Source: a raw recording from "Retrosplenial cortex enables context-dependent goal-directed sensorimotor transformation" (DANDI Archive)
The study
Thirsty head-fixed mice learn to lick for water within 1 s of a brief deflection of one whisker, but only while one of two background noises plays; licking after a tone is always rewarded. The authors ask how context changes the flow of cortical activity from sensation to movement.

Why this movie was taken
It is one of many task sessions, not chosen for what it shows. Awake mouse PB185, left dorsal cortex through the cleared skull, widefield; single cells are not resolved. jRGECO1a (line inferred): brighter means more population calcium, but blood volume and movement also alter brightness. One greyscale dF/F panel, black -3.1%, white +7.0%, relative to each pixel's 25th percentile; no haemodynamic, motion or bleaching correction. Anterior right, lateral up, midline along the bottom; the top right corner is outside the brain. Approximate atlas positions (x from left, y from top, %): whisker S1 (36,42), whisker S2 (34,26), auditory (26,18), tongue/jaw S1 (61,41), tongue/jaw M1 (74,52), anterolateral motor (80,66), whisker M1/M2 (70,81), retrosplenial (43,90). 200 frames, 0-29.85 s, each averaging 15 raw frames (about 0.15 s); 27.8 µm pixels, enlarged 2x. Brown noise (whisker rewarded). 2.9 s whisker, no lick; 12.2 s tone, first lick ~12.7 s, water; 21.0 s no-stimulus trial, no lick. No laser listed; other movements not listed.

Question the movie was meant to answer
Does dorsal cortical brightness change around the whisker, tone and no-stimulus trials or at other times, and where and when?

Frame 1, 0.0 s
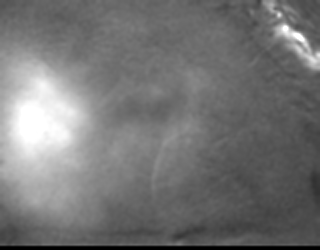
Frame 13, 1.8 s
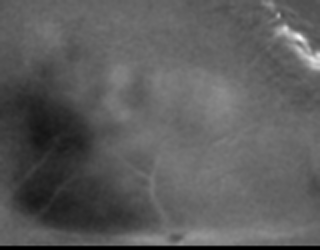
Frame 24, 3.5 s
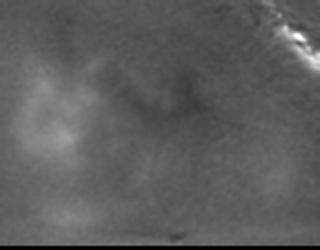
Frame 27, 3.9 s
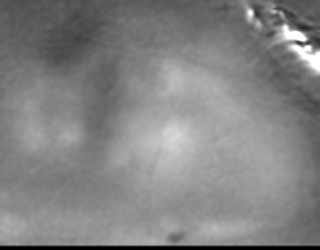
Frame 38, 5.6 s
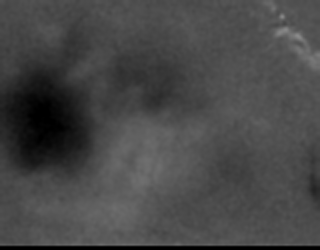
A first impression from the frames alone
Orofacial and frontal cortex is in a down-shift around the missed whisker deflection. At 2.5 s, about 0.4 s before the deflection, a large area over tongue/jaw S1, tongue/jaw M1 and toward anterolateral motor cortex is clearly low, and at 3.3 s cortex from the front of whisker S1 to tongue/jaw S1 is still low while whisker S1/S2 are weakly active. The notes describe the visual dips and the focus ahead of whisker S1 at this time but not this anterior low. It resembles the orofacial shutdowns at 11.2, 14.7 and 19.8 s. Before the successful tone trial the shutdown ended about 0.8 s before the tone. One hypothesis is that a low orofacial state when the sensory volley arrives blocks its conversion into licking. One trial of each type cannot test this, and the tone is also a different, always rewarded cue.

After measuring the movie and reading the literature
Mouth-movement cortex dips around missed whisker taps
In one trial in which a mouse did not lick within the allowed second after a whisker tap, the cortex controlling mouth and tongue dimmed in brief pulses from about 0.4 s before the tap to just after it, but similar dips happen often, and whether they matter for licking could not be tested.

The deciding test could not be run: none of the six movies contains a rewarded whisker hit, so nobody can say from them whether a low in mouth cortex goes with missing.

What is seen is one trial. In the noise in which a whisker tap is rewarded, the mouse was tapped at 2.9 s and no lick was listed within the allowed second. Tongue and jaw cortex was above baseline until 2.4 s, fell by about 2% in one frame at 2.55 s, was interrupted at 2.7 s by a bright focus, and fell again in the two frames covering 2.85-3.15 s. So it is a few pulses, not the continuous low described; anterolateral motor cortex was barely involved. At 2.55 s the low was regional, but by 2.85 s whisker and visual cortex had also fallen, so blood volume remains possible, although the calcium-insensitive movie changes more slowly.

Such dips are common: nine in 30 s, those near 6, 11.2, 14.7 and 19.9 s larger. A low this deep appears in roughly one window in ten.

Evidence against blocking is suggestive only. From 3.75 s the map resembles the rewarded lick (correlation about 0.9) and the picture edge moves. That suggests late mouth movement, but the same map score appears elsewhere without a listed lick and is low beside one listed lick, so it is not proof. The same mouse was equally low before a tap in a not-rewarded block with a first lick at 4.1 s, but that lick fell outside the response second. Silencing tongue/jaw sensory cortex increased licking in not-rewarded blocks.

Evidence for a link: 3 of 3 calcium-reporting rewarded misses, in two mice, have orofacial level in the lowest 6% of the clip at the tap frame, against 0 of 4 not-rewarded taps, 0 of 4 catch trials and 0 of 2 calcium-insensitive misses. I found this after looking. The frame includes 50-100 ms after the tap, the effect weakens after global subtraction, the last wholly pre-tap frame gives p 0.026, and the 3-frame pre-tap average is unremarkable. Part may be suppression evoked by the tap, as published for a delayed task.

The nearest paper reports larger slow fluctuations before misses, strongest in somatomotor cortex, but slightly lower mean level before responses, opposite to the proposal. The source paper compares jaw posture and inter-area correlations by outcome; I found no mean orofacial level before the tap, and its averaged imaging subtracts the last 250 ms. My reading is an ordinary fluctuation that coincided with the tap, possibly with a small evoked dip. Cause remains untested.

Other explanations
1. Low orofacial state blocks conversion of touch into licking (first reader; about 8%). Untested: 0 W+ hits available. For: 3/3 W+ misses low at the tap frame. Against: ALM and tjM1 rebound within 0.15-0.3 s and a lick-like map follows from 3.75 s, so at most delay; silencing tjS1 raised W- licking in this paper. Weak counterexample: a W- trial of the same mouse was equally low before the tap (tjS1 25th, tjM1 10th, ALM 20th percentile; this miss 25th, 8th, 15th) and has a first lick ~4.1 s, but that is 1.2 s after the tap, outside the response second and in the other context. Silencing ALM and wM1/2 reduced performance, which fits a frontal version of this idea, but ALM is hardly low here.
2. Tap-evoked orofacial suppression (about 15% for the part after 2.9 s; compatible with the best explanation). For: tap frame lower than the two before in 6 of 7 calcium whisker trials (mean z -1.08, p 0.002, post hoc; catch -0.08, p 0.43); rapid tjM1 suppression is published (PMC8285666). Against: 1 of 7 rises (z +1.43); cannot explain 2.55 s; in PB178 the fall began before the tap at both misses.
3. Late lick or other movement at about 3.75-4.5 s, so "missed" means late (about 50%; compatible). For: map correlation about 0.9 and edge motion. Against: no lick listed; neither sign is lick-specific (see observation).
4. Blood volume or motion (about 12%). For: no correction; whisker S1 and visual cortex also fall by 2.85 s; tdTomato has slow anterior dips to -2.9%. Against: largest tdTomato one-frame fall 1.1% against 2.2% here; edge still in frames 15-20. One tdTomato movie, another mouse.
5. Imposed 2-5 s no-lick period. Against as sole cause: catch trials share it; 0 of 4 are in the lowest 6%.

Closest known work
Nearest: PMC7758730 (opened): widefield, mice; more 3-6 Hz power before misses than choices, strongest in somatomotor cortex; mean baseline fluorescence slightly LOWER before choices. Same: ongoing cortical state before a miss. Differs: visual/auditory wheel task, power not trough timing, opposite sign for mean level. Left as new: only the possible alignment of an orofacial trough with the tap in whisker misses (3 of 3, untested against hits).
PMC8285666 (opened): transient tjM1/orofacial suppression after a whisker tap in expert hit trials, helping withhold early licks. Same region. Differs: follows the tap, delayed-lick task, hit trials.
PMC13313688 (source, opened): pre-tap jaw posture and correlations by outcome, not mean orofacial level.
PMC13346651 (opened): context activity of wM2 and ALM before the tap is reduced on misses. Same direction. Differs: spiking, coding direction, delay after a tone cue.
PMC6859494 (opened): tjM1 preparatory activity relates to small jaw movements and lick direction.
PMC7901152 (opened): sensory, motor and choice coding in S1, wMC, ALM; the passages read use prestimulus activity as baseline.

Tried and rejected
Continuous low from frame 15 to 23: rejected, frames 15-17 are above baseline and 22-23 mostly recovered. Clear ALM low: only frames 18 and 20. Same map as later shutdowns: weak except the 3.3 s frame. Low pre-tap 3-frame mean as an outcome marker: not unusual for W+ misses (p 0.16) or all whisker trials (p 0.22). Lick-map correlation as a lick detector: unreliable, see observation. Laser movie used only for dip frequency, since its trials have laser light and joins.
PROCESSING: averaging 15 raw frames puts 50-100 ms after the tap into the tap frame and so cannot separate pre-tap from evoked lows there; it cannot create the 2.55 s low. The 25th-percentile reference sets which values count as "low" but not the one-frame falls. The 30 s excerpt limits trial counts. Black clipping is rare in the orofacial region of this movie (0.3% of pixels).

